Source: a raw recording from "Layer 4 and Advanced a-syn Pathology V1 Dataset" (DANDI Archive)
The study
Alpha-synuclein preformed fibrils, which seed Lewy-like aggregates, were injected into mouse primary visual cortex (V1), and neuronal calcium was imaged there in vivo months later.

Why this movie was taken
One of many recordings collected to follow V1 activity in layer 4 (other mice) and at an advanced stage of pathology (this line). Live Thy1-jRGECO1a mouse 1127, 11 months after injection; the file does not say whether it got fibrils or was a control. Two-photon imaging of jRGECO1a, a red calcium indicator in excitatory neurons that brightens when they fire; it does not label aggregates. Run labelled DG, read as drifting gratings; stimulus times are not stored. Left: fluorescence, fixed contrast. Right: same field, dF/F against each pixel's 30th percentile in this clip, 0% black to +56% white; fine speckle is noise, embossed edges are tissue motion. Raw rate 10 Hz, 4 frames averaged (0.4 s per frame), 150 frames, 0-59.6 s on the clip's clock, an excerpt (raw frames 108-707 of 1500). Frames rigidly aligned and smoothed in time and space, so brief or small events are blurred; bleaching not corrected. Scale not recorded; orientation may be rotated or mirrored.

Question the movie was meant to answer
During a visual stimulation run, does calcium fluorescence in this V1 field change, and if so where, when and in how many cells?

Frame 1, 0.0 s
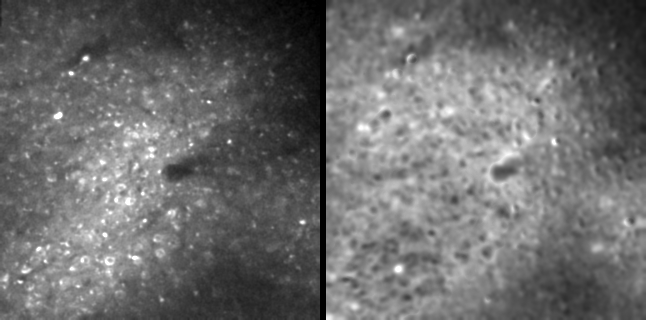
This is a patch of mouse primary visual cortex, where Thy1-driven jRGECO1a fills excitatory neurons and the felt of dendrites and axons (neuropil) between them. Spikes open voltage-gated calcium channels; the calcium binds the sensor, which brightens within tens of milliseconds and, in Thy1 lines, loses half its grating response within roughly 0.1-0.2 s (PMC6181368). In healthy V1, drifting gratings drive sparse, orientation-tuned subsets of cells, along with more widely shared neuropil signal. The experiment asks whether that activity is altered long after fibril seeding, but aggregates are unlabelled and this animal's treatment is unknown.

Many somata appear as rings, as expected when the sensor stays out of the nucleus, so these neurons have retained that normal distribution. A few compact, solid bright spots are probably overfilled cells or the lysosomal sensor deposits known for jRGECO1a (PMC4846379). The dark, elongated gap near the centre is probably a blood vessel, which lacks sensor.

The tissue begins in a raised state everywhere: fluorescence is about 30-40% above its later level in the centre and at the margins alike, the margins looking weaker only because dim areas are damped in the dF/F panel. Many small, soma-sized spots rise less than their surroundings. One cell-sized spot among the ring-shaped somata stands out strongly and is probably an active neuron. Shared neuropil activity could explain the diffuse rise, but unbleached sensor or a focus shift could too; its time course should help decide.

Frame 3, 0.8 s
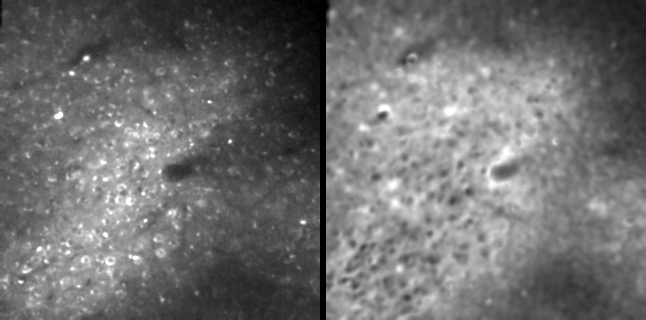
The one strongly active cell among the ring-shaped somata dims but does not fall silent, while the network around it stays raised. Its contrast over its surroundings drops by about a third between 0 and 0.8 s, so its firing has probably slackened, or a short burst that began before the clip is ending, with some calcium still bound to the sensor.

Meanwhile two neighbouring soma-sized spots left of the vessel brighten, the lower from 0.4 s and the upper mainly by 0.8 s, and are probably different neurons starting to fire. A spot further up, already raised, stays bright. So only a few cells change, and not together, as expected of sparse V1 firing; no grating onset can be assigned.

The central neuropil stays elevated and soma-sized dark spots persist, so most cell bodies still rise less than the neuropil. The paired bright and dark crescents on the overfilled cell show that the tissue shifted, so a focus change remains possible. Bleaching alone would hardly produce such opposite changes in single cells.

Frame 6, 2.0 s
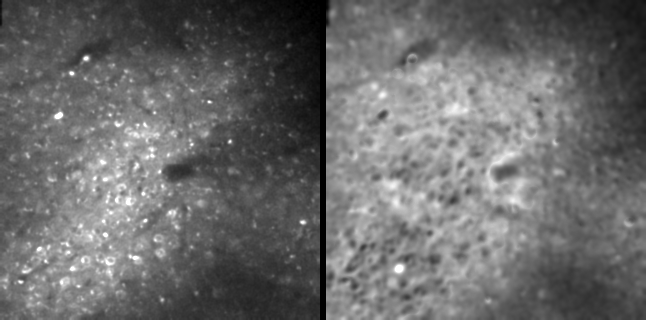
One neuron among the ring-shaped somata fires strongly again, the same cell that had dimmed earlier. Its signal starts climbing by 1.2 s, is bright by 1.6 s and peaks, so far, at 2.0 s, while the cell bodies around it stay dark against the neuropil. jRGECO1a rises within tens of milliseconds, so a climb lasting about a second suggests repeated spikes adding calcium faster than the cell clears it, though smoothing stretches the onset. Because its signal never returned to baseline in between, the cell is probably firing in one waxing and waning bout rather than in separate bursts; a grating could drive it, but so could spontaneous activity.

Other sites quieten: the pair left of the vessel and the spot above lose contrast, and a patch larger than a soma right of the vessel, probably dendrites or axons, fades by 1.6 s. The tissue shifted then, altering the vessel's edges and the overfilled cell's crescent, so a focus change may explain some of this fading. The diffuse neuropil signal eases slightly but remains raised.

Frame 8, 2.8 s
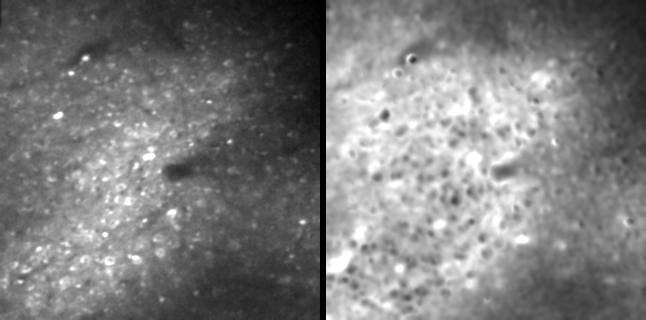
The network shifts from one or two active cells to a near-simultaneous, field-wide rise. Among the first sites to rise, at 2.4 s, are a soma-sized spot just left of the vessel and a patch much larger than a soma at the lower-left margin. By 2.8 s both are much brighter, several more compact spots join below and beyond the vessel, and the diffuse signal surges. The surge is not confined to the centre: fluorescence gains about 6-9 points in the centre, lower left and margins alike and grows in proportion to local sensor brightness, as calcium-bound sensor throughout the neuropil would, and unlike even stray light. Many cell bodies still stay darker than the neuropil, so probably a minority fire strongly while shared input drives calcium in dendrites and axons. The large marginal patch is probably neuropil or several cells together.

The earlier bursting neuron shrinks and dims as the others rise, so its burst was not locked to this event.

A grating onset or an arousal change could cause such recruitment. Bleaching cannot raise the signal. The tissue also moved, since overfilled cells gain dark-and-bright edges and compact spots lose about a sixth of their height, but blur alone should not brighten the whole field.

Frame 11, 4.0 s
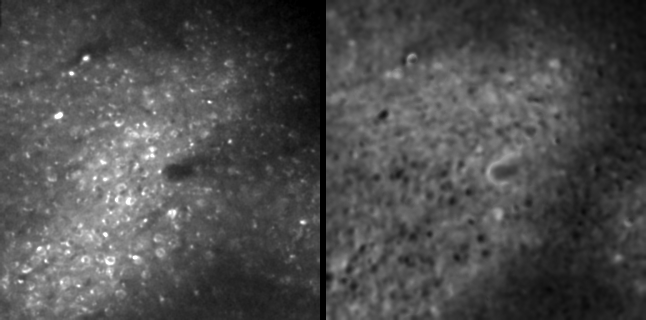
The network-wide event ends: neuropil holds through 3.2 s, then falls to a level below that at the start of the clip. The smaller soma-sized spots fade first, some already by 3.2 s, while the cell left of the vessel and the large marginal patch stay strong until then, dwindle by 3.6 s and are nearly gone at 4.0 s. One soma-sized site below the vessel runs against this: it has been climbing since 2.4 s and stands out most from its surroundings at 4.0 s, so that neuron is probably still firing after shared input has stopped. The fall of the rest over about 0.8 s fits calcium being cleared and unbound from jRGECO1a. Many soma-sized spots are now near zero dF/F, so those cells are probably at baseline.

So brief a reversal argues against bleaching as the main cause of the earlier elevation. Movement remains a partial rival: ring-shaped somata sharpen as the signal falls, and a bright rim appears around the vessel, so tissue shift, refocusing or vessel narrowing may contribute. A brief arousal or running bout could produce both activity and movement.

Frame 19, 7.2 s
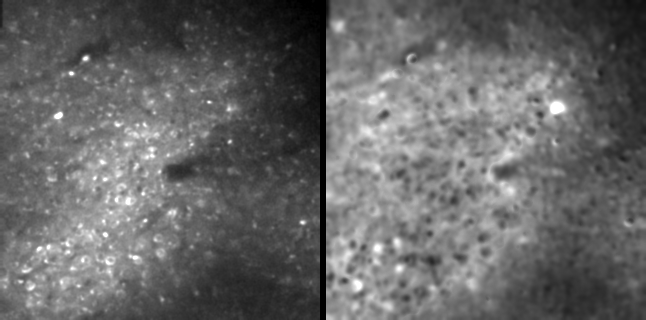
The cortex reaches its quietest point so far at 4.4-4.8 s, so the decline continued past 4.0 s, and then a second network-wide rise builds. The neuropil recovers first, modestly by 5.2 s and clearly by 5.6 s, and is brightest at 6.8 s, four seconds after the previous peak. It climbs over about two seconds, slower than the earlier surge, as if shared input were building up gradually.

Individual neurons join in turn. The site below the vessel that outlasted the first event is active again at 5.6-6.4 s. Near the lower-left margin one soma-sized spot brightens at 5.6-6.0 s and fades by 6.8 s, when a neighbour peaks; that neighbour has dimmed by 7.2 s, as a third lights further down. A cell up and right of the vessel appears by 6.8 s and strengthens at 7.2 s as the neuropil eases, standing out in raw fluorescence too, so it is probably firing strongly. A handful of cells are this active, consistent with tuned responses or spontaneous bursts.

Most somata stay dark against the neuropil. Their rings look softer mainly because diffuse light is added around them: the rings keep nearly all their own contrast as the signal climbs, so defocus explains little of this rise.

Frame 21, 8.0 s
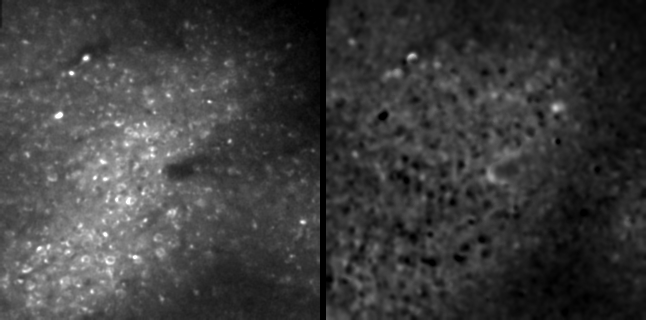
The second network-wide rise collapses, and faster than it built: the neuropil dims by 7.6 s and is far lower at 8.0 s, against about two seconds of climb. Shared input has probably stopped, letting dendrites and axons clear their calcium. Single cells end at different times. The two lower-left cells that led the event have faded by 7.6 s, but the third, nearer the corner, is at its strongest then and fades by 8.0 s. The neuron up and right of the vessel is also still strong at 7.6 s and only a small remnant at 8.0 s, so both probably fired later than the rest and are now clearing their calcium. Many other somata sink to about zero dF/F.

The overfilled cell left of the vessel also falls, from intermediate dF/F to zero or below. If it holds calcium-insensitive deposits, as suspected, this drop is optical, and compact spots across the field lose height at 7.6-8.0 s, so the tissue did move or defocus. Similar softening accompanied the surge at 2.8 s, when the signal went up, so movement alone cannot set the direction of these swings; it could accompany brief arousal or running.

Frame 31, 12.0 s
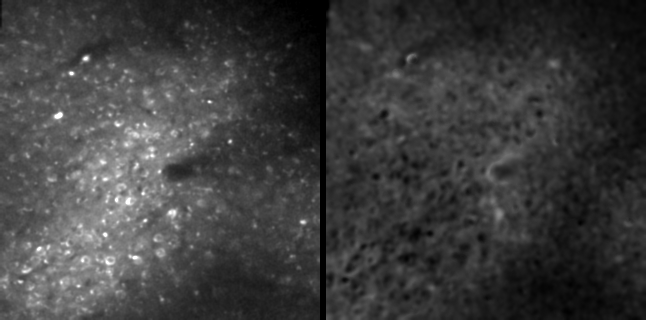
The network produces a third field-wide rise, this time carried mainly by neuropil. The signal climbs from its low at 8.0 s to well above it by 8.8 s and is strongest at 9.2 s, by a similar fraction in the centre and at the margins, yet few somata stand out beyond some pale patches larger than a cell. Shared synaptic input to dendrites and axons is probably recruiting few cell bodies strongly. The neuropil then eases through 10.0 s to a plateau around 10.8-11.2 s, reversing the slow-rise, fast-fall course of the second event.

Individual cells light up late in this decline. The bursting neuron among the lower-left rings fires again at 10.0-10.4 s. At 11.2 s about half a dozen separate sites brighten together, including one beside the overfilled cell, one near the upper margin, one below the vessel and two beyond it, so a scattered group of neurons is probably recruited at once. By 12.0 s these have faded, and a neighbouring site below the vessel is bright, at the same position as the cell that outlasted the first event at 4.0 s; it is probably one repeatedly active neuron.

The vessel's bright rim persists through this surge, weakening my earlier link between rim and falling signal.

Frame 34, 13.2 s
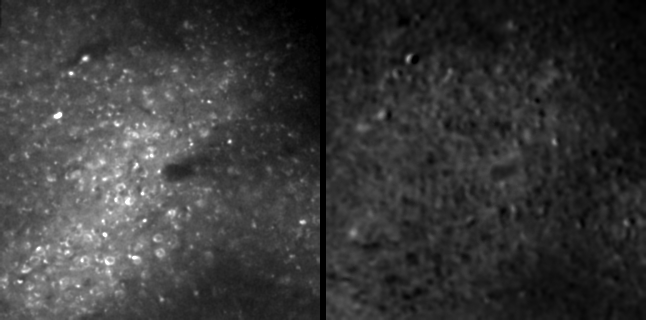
The third network event winds down, while single neurons still become active on their own schedule. Neuropil holds or recovers slightly at 12.4 s, then dims through 12.8 and 13.2 s, most clearly at the upper margin. Shared input is therefore probably waning gradually, without the abrupt collapse of the second event.

Against this decline, a soma-sized spot just below the overfilled cell left of the vessel appears at 12.4 s, is strong at 12.8 s and is fading by 13.2 s. It is probably a neuron firing a short burst, and a different one from the cell seen on the other side of the overfilled cell at 11.2 s. The cluster below the vessel loses its signal by 12.8 s, and a spot near the lower-left margin brightens by 13.2 s, so activity passes between a few cells.

The overfilled cells gain paired bright and dark sides and the vessel's rim disappears, which indicates a sideways tissue shift. The bright flank on the overfilled cell is therefore not firing, and the weaker contrast of the dark somata may be partly optical.

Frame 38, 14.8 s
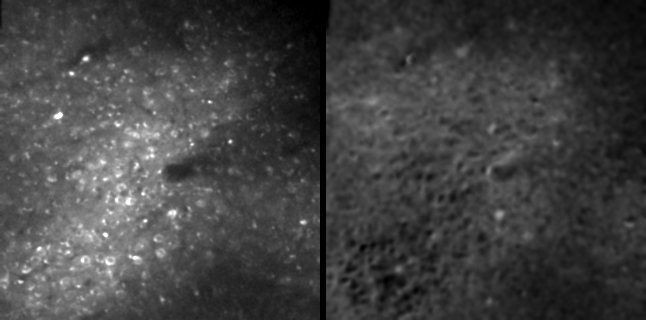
A fourth rise in shared activity begins, again carried mainly by neuropil. The signal climbs gradually from 13.6 to 14.4 s, most clearly above and around the vessel, and is still raised at 14.8 s. Renewed synaptic input to dendrites and axons probably drives it, since few cell bodies join.

Those few take turns. The spot near the lower-left margin fades by 13.6 s as a soma-sized site left of the vessel appears; it persists at 14.0 s and is nearly gone by 14.4 s, as after a short burst. At 14.8 s a cell below the vessel stands out in raw fluorescence too, so it is probably firing.

Somata toward the lower left darken from 14.0 s and sharply at 14.8 s, just as the overfilled cells' paired edges shrink and the vessel regains a rim. So sudden a shared drop probably reflects tissue movement or defocus more than silencing, which weakens my earlier reading of dark somata as weakly active cells.

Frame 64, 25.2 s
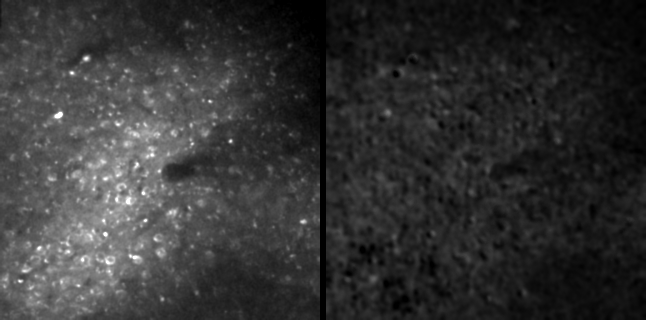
The cortex has settled into a quieter state than at 14.8 s: neuropil is moderately raised at 21.2-21.6 s, and after a dip and a weak rebound around 23.2 s it sinks close to its dF/F baseline at 24.0-24.8 s. By 25.2 s it recovers slightly, so shared input is probably fluctuating weakly rather than absent. The lower overall level could also include bleaching, which the rapid reversals seen earlier did not exclude.

A few neurons still fire within this quiet. Two soma-sized sites below the overfilled cell, left of the vessel, appear by 23.2 s and persist at 23.6 s; only a trace of the lower one remains at 24.0 s, as after short bursts. A third, up and right of the vessel, is active at about the same time. The cell below the vessel no longer stands out in raw fluorescence, so its burst has ended.

The spot at 24.8-25.2 s lies on the overfilled cell, which showed paired edges at 22.4 s, so movement is likelier than firing. Lower-left somata darken again at 25.2 s as neuropil recovers, again perhaps partly defocus.

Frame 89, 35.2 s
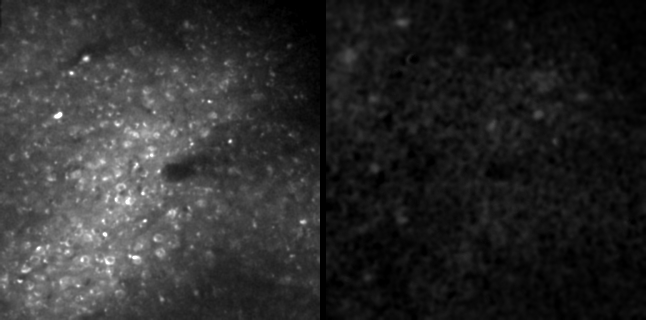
The network keeps pulsing weakly, with its deepest quiet yet between pulses, while two single neurons fire strongly. Neuropil peaks at 25.6 s, ebbs to about 29 s, recovers at 30.0 s and is only slightly raised by 31.2 s; it sinks through 31.6 s to almost nothing at 32.0-32.8 s, returns from 33.2 s, peaks at 34.4 s and eases again by 35.2 s. Peaks 4.4 s apart suggest shared synaptic input that lapses and resumes fairly regularly, at a lower level than in the early surges. Bleaching may lower this level, but the recovery shows it did not cause the trough.

Against this weak background a neuron below and beyond the vessel flashes at 26.4-27.2 s. One among the lower-left somata fires harder, from 29.6 s to a peak at 30.0 s and fading by 31.2 s, with a weaker neighbour, so strong single-cell firing persists when shared drive is low.

As neuropil returns, scattered neurons probably start firing. Soma-sized sites toward the upper margin appear by 34.4 s, two left of the vessel by 34.8 s, and others above and up and right of it stand out at 35.2 s, just as neuropil fades. Larger, hazier patches there are probably neuropil or out-of-focus cells. The lower-left somata no longer stand out as dark spots, supporting the optical reading of that contrast.

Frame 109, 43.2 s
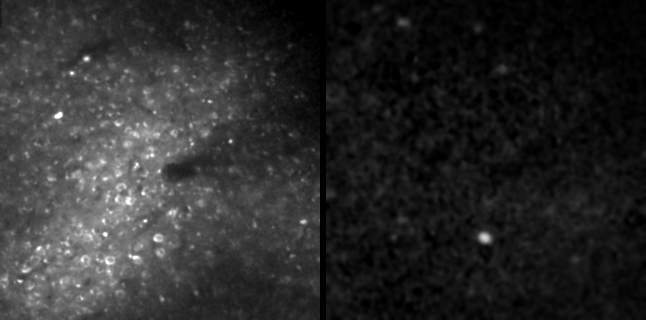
The network pulses once more, falls into a deeper quiet than at 32 s, and one neuron then fires strongly as activity returns. Neuropil is near its baseline at 36.0-37.2 s, recovers briefly to 38.4 s, is weak again at 39.2 s, fades through 40.0 s and sits at or below its baseline from 40.8 to 41.6 s; values below zero are clipped, so the true depth is hidden. Shared synaptic input has probably lapsed. The overfilled cell left of the vessel keeps a small signal while the rest goes dark, probably from movement, so an optical shift may deepen this trough, as may bleaching.

A ring-shaped neuron below the vessel takes part in both recoveries: it lights moderately at 37.6-38.0 s, falls quiet, rises again by 42.8 s and is far brighter at 43.2 s, when raw fluorescence also rises in its ring. Calcium is probably accumulating from repeated spikes. It lies further from the vessel than the cell active at 4.0, 12.0 and 14.8 s, so it is a different neuron. Two soma-sized sites to the lower left of the vessel appear faintly at 42.4 s and already dim at 43.2 s, so this neuron responds mostly alone, whether to a grating or spontaneously.

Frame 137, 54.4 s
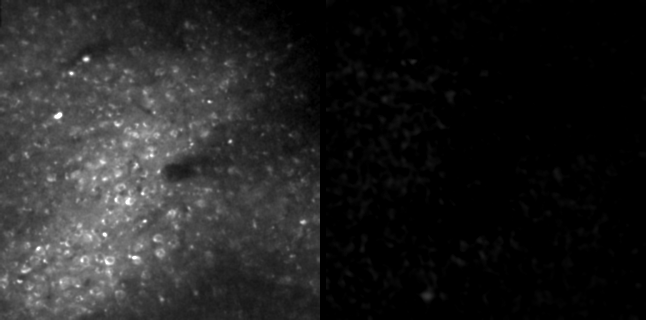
The network makes two short, weak recoveries at 45.6 and 49.6 s, each between troughs near 44.8, 48.8 and 50.8 s, and then stays low: from 50.4 to 52.8 s almost the whole field lies at or below baseline, including the overfilled cells. Low shared synaptic input probably contributes, but so drawn-out a low level, unlike the brief earlier troughs, makes bleaching or slow focus drift likelier contributors. Because baseline is the 30th percentile of a declining clip, black here need not mean complete silence; fluorescence still fluctuates by a few per cent.

Single neurons go on firing. The neuron below the vessel is back at baseline by 44.0 s, less than a second after its peak, just as another left of the vessel flashes; that one fires again at 45.6 s, when a few neighbours join. A cell toward the upper-left margin, beyond the overfilled cell, rises at 49.6 s, is strongest at 50.0 s and is nearly gone by 50.8 s, with a weaker ring-shaped soma lower left. A cell above the vessel is clear at 53.6 s and fades through 54.4 s, consistent with a short burst.

From 53.6 s fluorescence recovers slightly. It appears only left of the vessel and beyond its far side because the centre is still below the clipped baseline; the rise itself is similar everywhere, so it is probably weak shared input.

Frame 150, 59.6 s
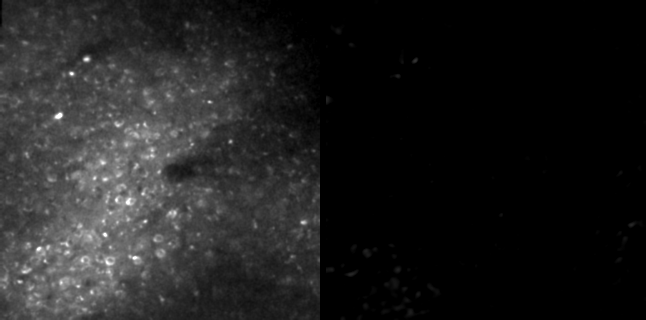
The network stays low to the end of the clip, while one neuron left of the vessel probably fires for several seconds. A trace of it appears at 55.2-56.0 s; it is clear at 56.8 s, strongest around 58.4-58.8 s and gone by 59.6 s, as calcium would build up under repeated spikes and clear once they stopped. It climbs while the neuropil is at a local low at 56.8 s, so this cell is probably active without much shared drive. A soma just below it joins at 57.2-58.4 s and one near the upper margin at 57.6-58.0 s. A ring-shaped neuron below the vessel brightens faintly at 56.0 and 58.0 s; it is the neighbour of the neuron that burst at 43.2 s, not that cell.

Neuropil returns only marginally at 58.0-58.8 s, then falls again. At 59.6 s many small spots appear among the lower-left somata, but edges of upper overfilled cells also brighten, so movement or refocusing is likelier than joint firing.

Overall, this field shows large shared surges and many single-cell events early, then weaker shared pulses and fewer active cells; bleaching or drift may exaggerate that decline, and neither gratings nor pathology can be assigned as cause from these frames alone.

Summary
This patch of mouse visual cortex combines shared activity with sparse firing of individual excitatory neurons. Spikes and synaptic input let calcium in, and jRGECO1a brightens. Dendrites and axons together report shared input, while cell bodies report individual firing. The whole field started raised, surged at 2.4-3.2 s, and collapsed to a low at 4.4-4.8 s. It rose again to 6.8 s, collapsed by 8.0 s, and made a third rise peaking at 9.2 s that ebbed slowly. Weaker pulses followed to the end, for example at 14.4, 25.6, 30.0, 34.4, 38.4 and 43.2 s, with troughs near 24, 32, 36, 41 and 45 s. From 50.4 s the dF/F panel is almost black because of its baseline, although fluorescence still fluctuates by a few per cent. Throughout, soma-sized sites lit briefly at different times, most often in the first 15 s. The early reversals are too fast for bleaching. Over the minute diffuse fluorescence fell by almost 30%, whereas compact bright spots lost only about a tenth to a seventh before the last frames, so bleaching or focus drift probably explains part of the decline and reduced shared activity part of it, unless thin neurites bleach faster than those spots.

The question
Yes, calcium fluorescence changes, in two ways. First, the whole field changes together (rise at 2.8 s, fall at 4.0 s, rise at 6.8 s, fall at 8.0 s, rise at 9.2 s). The rise is a similar fraction of local brightness in the centre and at the margins, as sensor in neuropil throughout the field would give; the central emphasis in the dF/F panel comes from damping of dim areas. Beneath the slow decline runs a rhythm of about 4 s, roughly 2% either side of the mean. Other grating runs from the same and other mice also have their strongest rhythm near 4 s, clearly in two and weakly in two, whereas the one spontaneous run does not. The rhythm is therefore probably driven by gratings on a 4 s cycle, though stimulus times are needed to prove it. Second, about 30 soma-sized sites brighten over the minute (15 to 65 depending on threshold, against 0 to 3 equally large dimmings), usually a few at a time and at most about half a dozen at the middle threshold; 2.0, 7.2, 11.2, 30.0, 43.2 and 58.4 s show clear examples. About two thirds of them are active in the first 15 s. No single cell can be called grating-tuned, and without treatment or a control nothing can be linked to pathology.

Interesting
1. Shared activity recurs about every 4 s (best period 4.1 s), with peaks 4.0-4.8 s apart from 25.6 to 43.2 s and a few extra ones between. Timed from the start of each recording, the rhythm peaks at a similar phase, within about 0.5 s, in this run and the two clearest other grating runs. A repeating stimulus is the likeliest cause; confidence is moderate to high for the rhythm and moderate for the cause. Test it with stimulus logs and a grey-screen run in this mouse.

2. One site just below the vessel is active at 4.0, 5.6-6.0, 12.0 and 14.8 s, then hardly at all. A separate ring-shaped neuron further below fires at 38.0 s and strongly at 43.2 s, and its own neighbour glows faintly at 58.0 s. So this small area holds several repeatedly active cells with different timing, which could reflect different orientation preferences. Confidence is high that the sites are distinct, low for tuning. Test it by extracting motion-corrected, neuropil-subtracted traces across all 1500 frames and sorting them by grating direction.

3. Tissue movement accompanies some swings but does not set their direction: compact spots soften to a similar degree at 2.8-3.2 s, when the field brightens, and at 7.6-8.0 s, when it dims. Running or arousal may drive both activity and movement. Confidence is moderate for the dissociation, low for the cause. Test it with running and pupil records plus a calcium-insensitive reference fluorophore.

